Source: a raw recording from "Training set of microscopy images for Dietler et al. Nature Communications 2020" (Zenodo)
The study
The authors gathered phase-contrast images of live budding yeast (Saccharomyces cerevisiae, W303 background) to train YeaZ, a neural network for cell segmentation. The collection covers normally growing, cell-cycle-arrested mutant and DNA-damaged cells, in glucose, galactose or raffinose, so that the training images are varied.

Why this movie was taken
It is one recording among many in that training set, not a designated control or a test of a stated hypothesis, and it may be uneventful. Its genotype, sugar, treatment and any stimulus times are not recorded. By the paper's general methods, cells grew in a CellASIC microfluidic chip in synthetic complete medium and were imaged at 60x. There is a single greyscale phase-contrast channel and no fluorescent marker; bright rims around cells are phase halos. The field is the authors' crop of a larger image (inferred from the file name), 256 x 256 pixels at about 0.108 µm per pixel (inferred). The 41 frames are in stored order, inferred to be time order; the frame interval, its evenness and the real start and end times are unknown. Contrast scaling is fixed, with no registration, so shifts of the whole field may remain.
Question for the viewer (the record states none for this movie): what, if anything, changes in the number, size, shape, position and internal appearance of the cells, and in which frames?

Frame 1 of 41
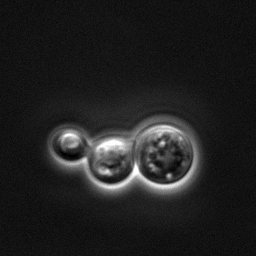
Three budding yeast cells sit in a chain, each enclosed by a stiff glucan-chitin wall that turgor pressure keeps rounded. In *S. cerevisiae* generally, a cell that passes Start in G1 polarises actin and secretion toward one site and pushes out a bud through a septin-ringed neck. The nucleus then divides across that neck, and a chitinous septum separates the daughter. A DNA-damage checkpoint or a cell-cycle mutation can stop division while growth continues, giving oversized cells. This recording's genotype, sugar and treatment are unknown, so what it can test is whether these cells bud, enlarge, divide or stall.

At the start, the cells span about 3.7, 4.8 and 6.3 µm, using the inferred scale. The smallest meets the middle cell at a narrow junction, so it is either a large bud or a daughter still attached after cytokinesis; phase contrast alone cannot show whether the septum is closed. The largest cell is crowded with dark and bright granules, probably vacuole fragments, lipid droplets or other dense bodies, which may reflect age or stress. The middle cell has a patchier interior, and the smallest has one bright rounded compartment, probably its vacuole. All three have intact outlines, and neither larger cell shows an obvious new small bud.

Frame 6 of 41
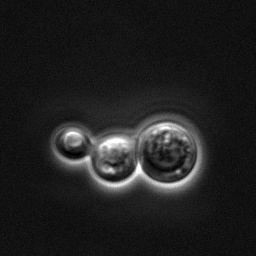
The largest cell is the active one: its organelles are reshuffled in every frame, while its two neighbours keep almost fixed interiors. Its bright and dark granules change neighbours and positions through frames 2 to 4. By frames 5 and 6 they look finer and gather toward one side, and a smooth dark arc outlines a rounded region opposite. That arc may be the edge of a large vacuole, perhaps formed by fusion of smaller lobes, or it may be an organelle rotating into the focal plane. Such movement usually needs a fluid cytoplasm, kept mobile by motor-driven transport and metabolic activity, so this cell is probably alive.

The middle cell keeps the same bright patches and dark fold, and the smallest keeps its single compartment. This stillness could mean quiescence, a stiffened cytoplasm or death, although their outlines remain intact. No bud emerges and the narrow junction persists. The largest cell has already widened slightly, from about 6.3 to 6.4 µm, in small steps from frame to frame that its neighbours do not share, so it is probably growing slowly.

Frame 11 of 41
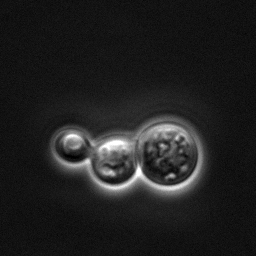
The largest cell keeps remodelling its interior, and the smooth compartment suggested earlier does not last. Its dark arc is still clear in frame 7, weakens through frames 8 and 9, and by frame 10 coarse bright and dark bodies fill most of the cell. A large vacuole may have broken into lobes, as yeast vacuoles do by fission under osmotic or other stress, but organelles turning through the focal plane would look similar, so the vacuole reading is now weaker.

A compact bright body stands out near the cortex in frame 7, shifts along the cell edge through frame 10, and looks elongated or paired by frame 11. It could be a lipid droplet or a small vacuole lobe.

The middle and smallest cells keep the same internal patterns and remain joined at their neck, so the contrast in activity persists. The largest cell reaches about 6.5 µm, a small but steady gain that amounts to roughly a tenth more volume than at the start if it is spherical. It is growing slowly without budding, while its neighbours stay the same size.

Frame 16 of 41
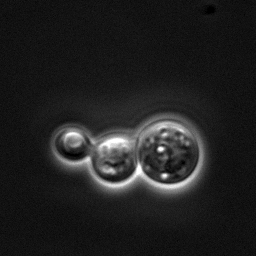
The largest cell is still churning its contents, and its coarse mottling gives way to fewer, more discrete bright bodies against a smoother background. One body near the cell centre is bright in frame 12, dim in frame 13 and bright again from 14 to 16, as expected if it drifts through the focal plane, though it may not be the same body each time. A curved dark line partly surrounds it in frames 15 and 16, perhaps a vacuole or nuclear edge. The cortical body noted earlier stays near the cell edge, splits visibly into two in frame 13, then looks compact by frame 16. Such compact, highly refractile bodies are probably lipid droplets, making a vacuole lobe less likely.

This cell now spans about 6.6 µm against 6.3 at the start, so its bud-free growth is real but very slow: it gains less than 0.1 µm over these five frames. The middle and smallest cells keep their interiors, sizes and neck, so neither shows any sign of cell-cycle progress.

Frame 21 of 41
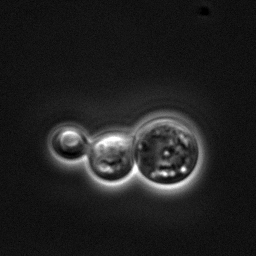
The largest cell changes pace: after a long stretch of very slow growth it begins to expand about five times faster per frame from around frame 19, evenly all round rather than through a bud. It spans about 6.9 µm, against 6.6 at frame 16 and 6.3 at the start. Its neighbours keep their sizes, which argues against a focus or scale effect, and it gradually nudges the joined pair aside, its centre now about 0.17 µm farther from the middle cell's. Unpolarised wall expansion without budding fits a cell arrested before budding, a long G1, or a cell resuming growth after a lag, but the cause is unknown, and an uneven frame interval could exaggerate the change.

Inside, a central bright body with a curved tail persists through frames 16 to 18, then breaks up or leaves focus. By frame 20 small ringed bodies scatter widely, and in frame 21 several bright ones line up near the cortex beside a smoother region, perhaps droplets pushed around a vacuole. The cortical body I followed earlier gives way to several smaller ones in frame 17 and is lost by frame 19, so it was probably not one lasting object.

The middle and smallest cells remain static and joined.

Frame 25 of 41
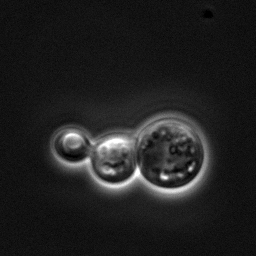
The largest cell keeps swelling evenly and fast without budding, and its organelles are now mostly confined to a peripheral layer. It spans about 7.3 µm, against 6.9 at frame 21 and 6.3 at the start. If it is roughly spherical, its volume has risen by about 55%, while its neighbours have not measurably grown. Cell-cycle arrest with continued biosynthesis would produce this, but an expanding vacuole could supply part of the volume.

That second possibility gains some support. In frame 22, soon after growth sped up, the centre of the cell clears, and by frame 23 small bodies encircle a broad smooth region, as if a large vacuole pushed the cytoplasm outward. The row of refractile bodies at the cortex stays in one sector through frame 24 and becomes more broken up in 25, so it outlasts most earlier arrangements; these are probably lipid droplets. The central body shifts between frames 21 and 23, then is lost as ringed bodies cluster to one side in 24 and 25. It could lie inside the vacuole or above it.

The middle and smallest cells remain static and joined.

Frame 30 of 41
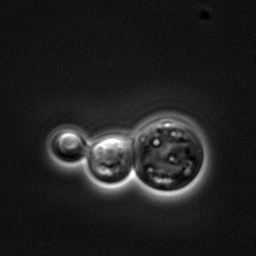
The largest cell keeps expanding evenly without budding, reaching about 7.9 µm against 7.3 at frame 25. If it is roughly spherical, its volume is now between 80 and 95% above the start, most of it gained since about frame 19, still consistent with biosynthesis continuing while budding is blocked or delayed. Yeast held back from budding by inactivating the polarity protein Bem1 also grow evenly over their whole surface (PMC6303054).

Its peripheral arrangement persists through frames 26 to 28, with small bodies surrounding a broad smooth region, which strengthens the large-vacuole reading. In frames 29 and 30 a ringed body appears over that region; it could lie in cytoplasm above or below the vacuole, or inside it. Some bodies now last longer: the cortical row stays in one sector throughout, and a round, highly refractile body visible from frame 28 slides toward the middle cell by 29, then nearly stops. These are probably lipid droplets, held loosely in a thin cytoplasmic layer.

The middle and smallest cells remain static and joined. Much of their movement is drift of the whole field, but the growing cell still pushes them: its centre is now about 0.36 µm farther from the middle cell's than at the start, while the pair keep their spacing.

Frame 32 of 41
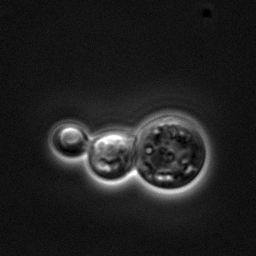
The largest cell stops expanding, although no bud is visible yet. It holds about 7.8 µm in frames 31 and 32, when the pace of the preceding frames would have added about 0.2 µm. In yeast generally, expansion of the whole wall gives way to local growth when secretion polarises toward a bud site, so this cell may be preparing to bud, but a loss of growth for another reason would look the same.

At the same time the middle cell starts to move away from it. Their centres separate by about 0.1 µm in each frame, several times faster than before, although the larger cell is no longer widening, so something other than its swelling now parts them. The smallest cell tilts with its neighbour about the persistent neck, and both keep their sizes and largely the same interiors.

The largest cell's cytoplasm stays mobile. The round refractile body holds its place into frame 31, then shifts about 1.6 µm along the cell's edge and sits beside the middle cell by frame 32, as a lipid droplet carried in thin, fluid cytoplasm around a vacuole would. The smooth central region is clearest in frame 31, but by 32 dark granules and a small ring lie over it, probably in cytoplasm above or below a vacuole. The cortical row stays in its sector while its pieces rearrange.

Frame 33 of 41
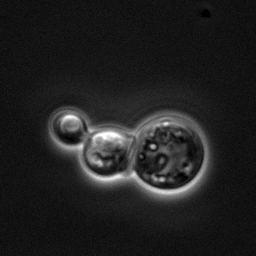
The middle and smallest cells swing together against the largest cell and partly separate from it, turning the slight parting of the last two frames into an obvious mechanical change in the chain. The smallest moves about 1.3 µm and the middle cell about 0.5 µm relative to the largest, well beyond the field drift. The middle cell's dark fold turns with the pair and the neck holds, so the two move as one joined unit.

Where the middle and largest cells meet, a pale wedge opens and a faint blunt projection appears at one end. This could be two walls peeling apart, perhaps along an old septum, with the pair pushed by medium flow. It could also be an out-of-focus bud forming in the cleft, which would fit the halt in the larger cell's expansion, but one frame cannot decide. Swelling of the larger cell is an unlikely cause, because it stays near 7.8-7.9 µm.

Its round refractile body shifts only slightly inward, a smaller ringed body appears beside it, and the central ring lengthens and moves, so its cytoplasm remains fluid.

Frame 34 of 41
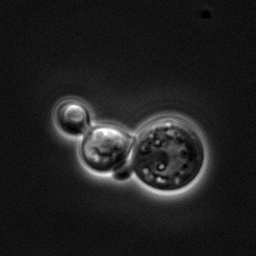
A bud is now probably growing in the cleft between the middle and largest cells. The faint projection of frame 33 has become a dark, rounded lobe about 1.5 µm across, which favours a bud over simple wall peeling. Its parent is unclear: a dark band links it to the middle cell's edge, but this could be overlap. The largest cell is the likelier parent, because it has been growing and its width has barely changed since frame 30, as expected if secretion has turned from the whole wall to a bud site. If so, its budding was delayed rather than blocked.

The joined pair swings further, by about 1.3 µm at the smallest cell, hinging on the remaining contact as the cleft opens beside the lobe. An expanding bud could lever the pair away, making medium flow a less necessary explanation.

The largest cell's granules again surround a smooth region, supporting a large vacuole, while the pair's interiors stay almost unchanged.

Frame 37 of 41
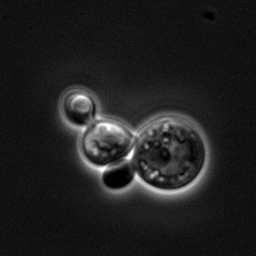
The largest cell has committed to budding: the lobe in the cleft grows in every frame, from about 1.4 µm long in frame 34 to 3.2 µm in 37, too steady for wall peeling or focus drift. A narrow grey bridge now links it to the largest cell, while a pale gap separates it from the middle cell, which strengthens that parentage. The mother stays near 7.8 µm, as expected if polarised secretion now sends new wall and membrane into the bud. Budding was therefore delayed, not permanently blocked, though the cause remains unknown.

The bud looks darker than either neighbour, so it probably holds dense, ribosome-rich cytoplasm with no large vacuole yet, although most of it is at the black limit of the display, which could hide faint organelles. In its mother, granules still surround a smooth, probably vacuolar region; a rounded darker area on the bud-facing side could be the nucleus, but phase contrast cannot identify it.

The joined pair keeps pivoting about its remaining contact, more slowly than before, consistent with the bud prying it away. Its interiors remain static.

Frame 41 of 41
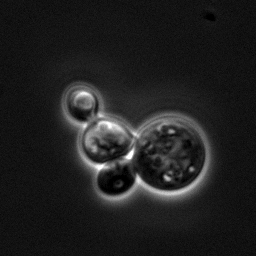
The new bud is now probably receiving organelles as well as wall and membrane. It is almost evenly dark in frame 37, a faint pale spot shows near its far end in frames 38 and 39, and a small ringed body with a bright spot appears in frame 40. A ring remains in frame 41, and mottled material shows on the side facing the middle cell, near the neck. These are probably vacuole pieces or lipid droplets, though they could also have formed in the bud or moved into focus; yeast generally carries vacuole into small buds by myosin V on actin cables, before the nucleus enters (PMC8627559). The bud lengthens from about 3.2 to 3.9 µm and widens from about 2.1 to 2.9 µm. Its width thus grows proportionally more, consistent with secretion spreading from the tip over its whole surface.

The mother stays near 7.8-7.9 µm, while its smooth region gives way to scattered granules from frame 39, perhaps as the vacuole fragments or leaves focus. The rounded dark area is sharper in frame 38 and then lost, so its nuclear identity remains unproven.

The pair pivots slowly, probably pushed by the bud, with static interiors throughout. The movie ends with the bud attached and no visible division.

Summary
Budding yeast couple growth to division: a cell enlarges in G1, passes Start, then directs secretion to one site to build a bud. Only the largest of the three cells visibly did this, in three phases. It widened very slowly from 6.3 to about 6.7 µm until about frame 19, expanded evenly some five times faster per frame to 7.9 µm at frame 30, then stopped abruptly. Its volume nearly doubled (a gain of 80 to 95% if spherical) while its organelles moved constantly. From frame 22 they often surrounded a smooth region, probably a large vacuole. The middle cell began to part from it in frames 31 and 32, a faint projection appeared in frame 33, and this became a rounded lobe by 34. By frame 41 this bud measured about 3.9 by 2.9 µm, while its mother stayed near 7.9 µm, as expected when new wall goes mainly to the bud. A ringed body is clear in the bud from frame 40. The middle and smallest cells stayed joined with nearly unchanged interiors, and pivoted strongly from frame 33, probably levered by the bud. Their physiological state and the reason for the long bud-free phase remain unknown.

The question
The movie answers the descriptive question clearly, but the causes only partly. Three cell bodies become four when the bud appears (faint in frame 33, clear from 34), and no separation is visible by frame 41. Only the largest original cell clearly enlarges, mostly in frames 19 to 30, and its interior rearranges throughout. The joined pair keeps its sizes and internal patterns. It is pushed gently outward while the largest cell grows, parts from it from frame 31 and swings by nearly 40 degrees between frames 32 and 41, and the middle cell's outline becomes teardrop-shaped toward its contact with the largest cell. Without the frame interval, genotype or treatment, I cannot give growth rates in time, exclude an uneven interval behind the change of pace, or distinguish a long G1 from a released arrest. The bud's parent is very probably the largest cell.

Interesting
1. The bud emerges beside the mother's contact with the middle cell, whose pointed end still touches her. The middle cell may be an earlier daughter, with budding near an old division site. Confidence is low, because ploidy and lineage are unknown and W303 commonly carries a *bud4* defect that weakens axial budding. Calcofluor staining of bud scars and earlier lineage imaging would test this.

2. Two attached cells stay static beside a neighbour that speeds up and buds in the same chamber. They may be quiescent, arrested or dead, and the active cell may be leaving a lag. After a shift to a less favourable environment, clonal yeast can split into cells that resume growth after a variable lag and cells that stay arrested (PMC12642563, a preprint), but no shift is recorded here. I am confident of the contrast in activity, not its cause. A viability dye, cytoplasmic particle tracking and longer imaging in fresh medium would separate these.

3. The mother's even growth stops at frame 30, about three frames before a bud can be seen, after a probable vacuole expands alongside the fast growth. Growth is probably redirected to the bud, but the bud then adds volume at only about a third of the mother's earlier rate or less, so total growth seems to fall too; the vacuole may have supplied part of the earlier gain. Confidence is high for the halt, moderate for redirection and low for the vacuole. A vacuole membrane marker, a Whi5 reporter and a polarity marker such as Cdc42 or Sec4 would test these.

